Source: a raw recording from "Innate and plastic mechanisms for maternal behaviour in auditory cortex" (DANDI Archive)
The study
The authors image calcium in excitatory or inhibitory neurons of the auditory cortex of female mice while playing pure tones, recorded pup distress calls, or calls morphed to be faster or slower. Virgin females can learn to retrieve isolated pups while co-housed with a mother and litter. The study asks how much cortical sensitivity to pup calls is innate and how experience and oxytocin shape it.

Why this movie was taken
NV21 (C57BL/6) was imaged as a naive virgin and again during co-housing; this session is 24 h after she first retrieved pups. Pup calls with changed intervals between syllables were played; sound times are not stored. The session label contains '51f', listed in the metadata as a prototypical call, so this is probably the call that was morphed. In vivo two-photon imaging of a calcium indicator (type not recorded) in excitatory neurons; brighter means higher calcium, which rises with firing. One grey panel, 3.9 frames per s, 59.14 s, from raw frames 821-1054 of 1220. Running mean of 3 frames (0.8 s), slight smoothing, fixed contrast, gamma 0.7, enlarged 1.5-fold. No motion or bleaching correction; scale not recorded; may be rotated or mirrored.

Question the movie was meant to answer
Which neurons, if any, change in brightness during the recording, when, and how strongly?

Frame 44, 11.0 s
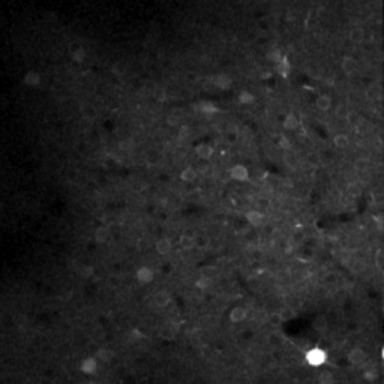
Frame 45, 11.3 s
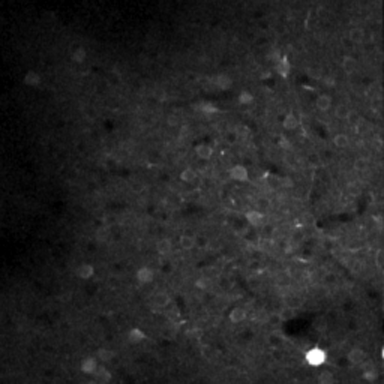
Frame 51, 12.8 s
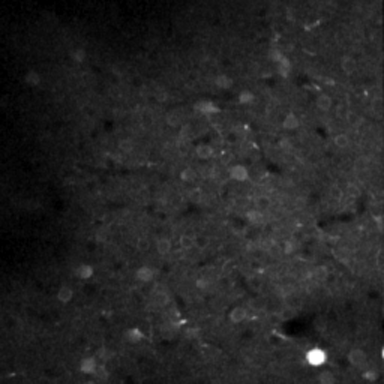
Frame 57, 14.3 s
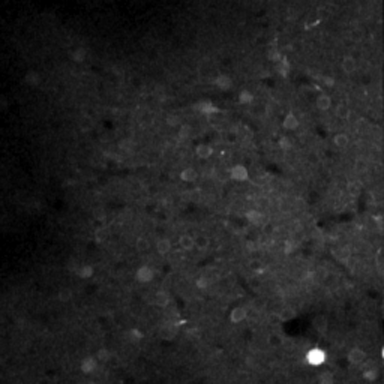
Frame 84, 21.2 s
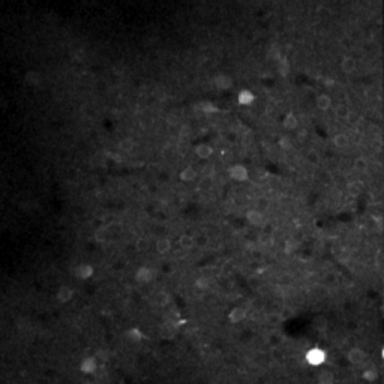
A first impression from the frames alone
Spatially separate neurite fragments repeat as two fixed sets, like two hidden cells firing. Seen: the short rod and the thin process beside the triangular soma are lit together near 11.0-11.3, 23.3-23.6, 40.5 and 45.1 s. A vertical process at the upper edge also appears at the first three times. A second combination recurs near 12.8-14.3 and 33.8 s: an oblique upper-edge segment and a rod segment displaced slightly along the first, without the process by the triangular soma. Inference: each set may be branches of one out-of-plane neuron, or axons of co-driven cells, so two unseen units could be read out from fragments. The notes treat these as unrelated neurite flashes. The membership comes from a limited number of sampled frames.

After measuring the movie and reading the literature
Scattered nerve-fibre pieces flash as two separate groups
Separated pieces of nerve fibre in a mouse's auditory cortex light up as two independent groups, one flashing together four times and the other twice; one hidden nerve cell per group is the simplest but unproven explanation, and the first group flashes together again in a second recording of the same spot.

In this clip from a virgin mouse learning to care for pups, short pieces of nerve fibre flash in the upper right of the field. The first reader thought they formed two fixed sets, each perhaps one hidden cell. The sets are real. One cell per set is likely but cannot be proven: that needs a z-stack, and sound times to rule out shared drive, and neither exists here.

Set A is a vertical process near the top edge, a short rod, and a thin process beside a triangular cell body. All three flash at four of four events, frames 45, 93, 160 and 177. Their traces correlate at 0.88-0.90, which 5,000 circular shifts never matched. Of 300 bright spots in the field, only three rise at all four events, and all are A pieces. Set B is an oblique process, a rod nine pixels away and one added piece. All three flash at two of two events. Two events are thin evidence: random pairs of times sometimes caught as many spots. A and B are uncorrelated (0.01).

Processing is not the cause. The field moved at most 0.35 pixel, and neither movement, focus proxy nor background tracks the flashes. The running mean blurs timing, but agreement holds in frames whose averages do not overlap.

With unchanged outlines, A's core correlates again (0.74-0.86) in the one other recording of this field at this stage. Three of four joint rises are clear in all pieces; one is weak in one piece. One added piece did not follow and B was absent.

Some measurements go against a single cell. The vertical piece's brightness relative to the rod changes beyond noise, and in the second recording it rose once almost alone. Two of the four A events fall within widespread activity, which fits shared drive; the other two are sparse. No cell body tested followed A in the main movie. I put one neuron at about 70% for A's core and 55% for B, and two distinct sources at about 95%.

None of this is surprising. Branches of one cortical neuron in a single plane are known to be highly correlated and distinct from a neighbour's (PMC6974354), and grouping disconnected pieces by correlation is an established step (PMC12121936; PMC10860604). Only this instance is new. The source paper could not be read; its dataset record does not mention fragments. The practical point is small: counting fragments separately may count one cell several times.

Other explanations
1) Several cells or axons driven together. About 27% for A, 40% for B. For: sounds were played; the A events at 45 and 177 coincide with widespread activity; the vertical piece scales differently and once rises alone. Against: the events at 93 and 160 are sparse (8 and 11 of 300 spots) yet light all core pieces; only A pieces rise at all four; the group holds in a second recording.
2) Movement or focus shifts one fibre between 'A' and 'B' positions. Under 3%. Against: shift at most 0.35 px for rods about 9 px apart, upper pieces differently oriented, focus proxy unrelated. A depth difference between recordings may explain B's absence.
3) Neuropil bleed, averaging or shared noise. Under 2%. Neuropil r 0.00 and 0.08; no correlation outside A events; agreement survives non-overlapping frames. Outside B events r is 0.27-0.53, from minor joint rises or shared background.
4) Chance. Under 1% for A; for B about 5%, because random pairs of times can catch as many spots.
5) Glial processes. Under 3%: fast rise, thin segments, recording labelled excitatory neurons; not formally excluded.

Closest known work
Nearest: PMC6974354 (passages opened). In mouse V1 layer 5 neurons, apical tuft branches of one neuron in a single plane are highly correlated (mean r 0.92, 25 fields, 14 neurons), a branch of another neuron is not, and branch-specific events are under 3%. Same: correlated pieces separate neurons. Different: sparse labelling and z-stacks proved identity there; here dense labelling, auditory cortex, no stack. Left as new: only this instance.
PMC12121936 (passages opened): groups disconnected axon ROIs in hippocampal CA1 by correlation, with r=0.8 as a threshold. Same logic; different region, with ground-truth-like groups.
PMC10860604 (passages opened): visual-cortex dendrite imaging using extraction that allows spatially discontinuous ROIs. Same idea as a routine step.
PMC6342523 CaImAn (search listing only, a check, not opened): general component extraction.
PMC9233502 (search listing only, a check, not opened): tuft and basal dendrites of layer 2/3 auditory cortex; abstract concerns learning.

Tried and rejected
Parent soma: ring under the rod (lit only at 93), ring (348,65) (only 177), triangular soma, (245,97), (285,68), (20,323); none follows A in the main movie. (285,68) reached r=0.64 in rec_15980761 through one event near frame 99, being silent at 65, 85 and 219. Extra B members (247,127), (254,145), (366,92), (267,174): r 0.28-0.58 with the B core and other timing, rejected. (283,135) dropped from A after failing in the second recording. Constant amplitude ratios: fail for the vertical piece. Onset order: inconsistent and limited by the running mean. Pixel-level shift null: clear for A (maximum 11 vs 232 pixels) but not for B (up to 350 vs 246). Random-time null: clear for A, not for B.

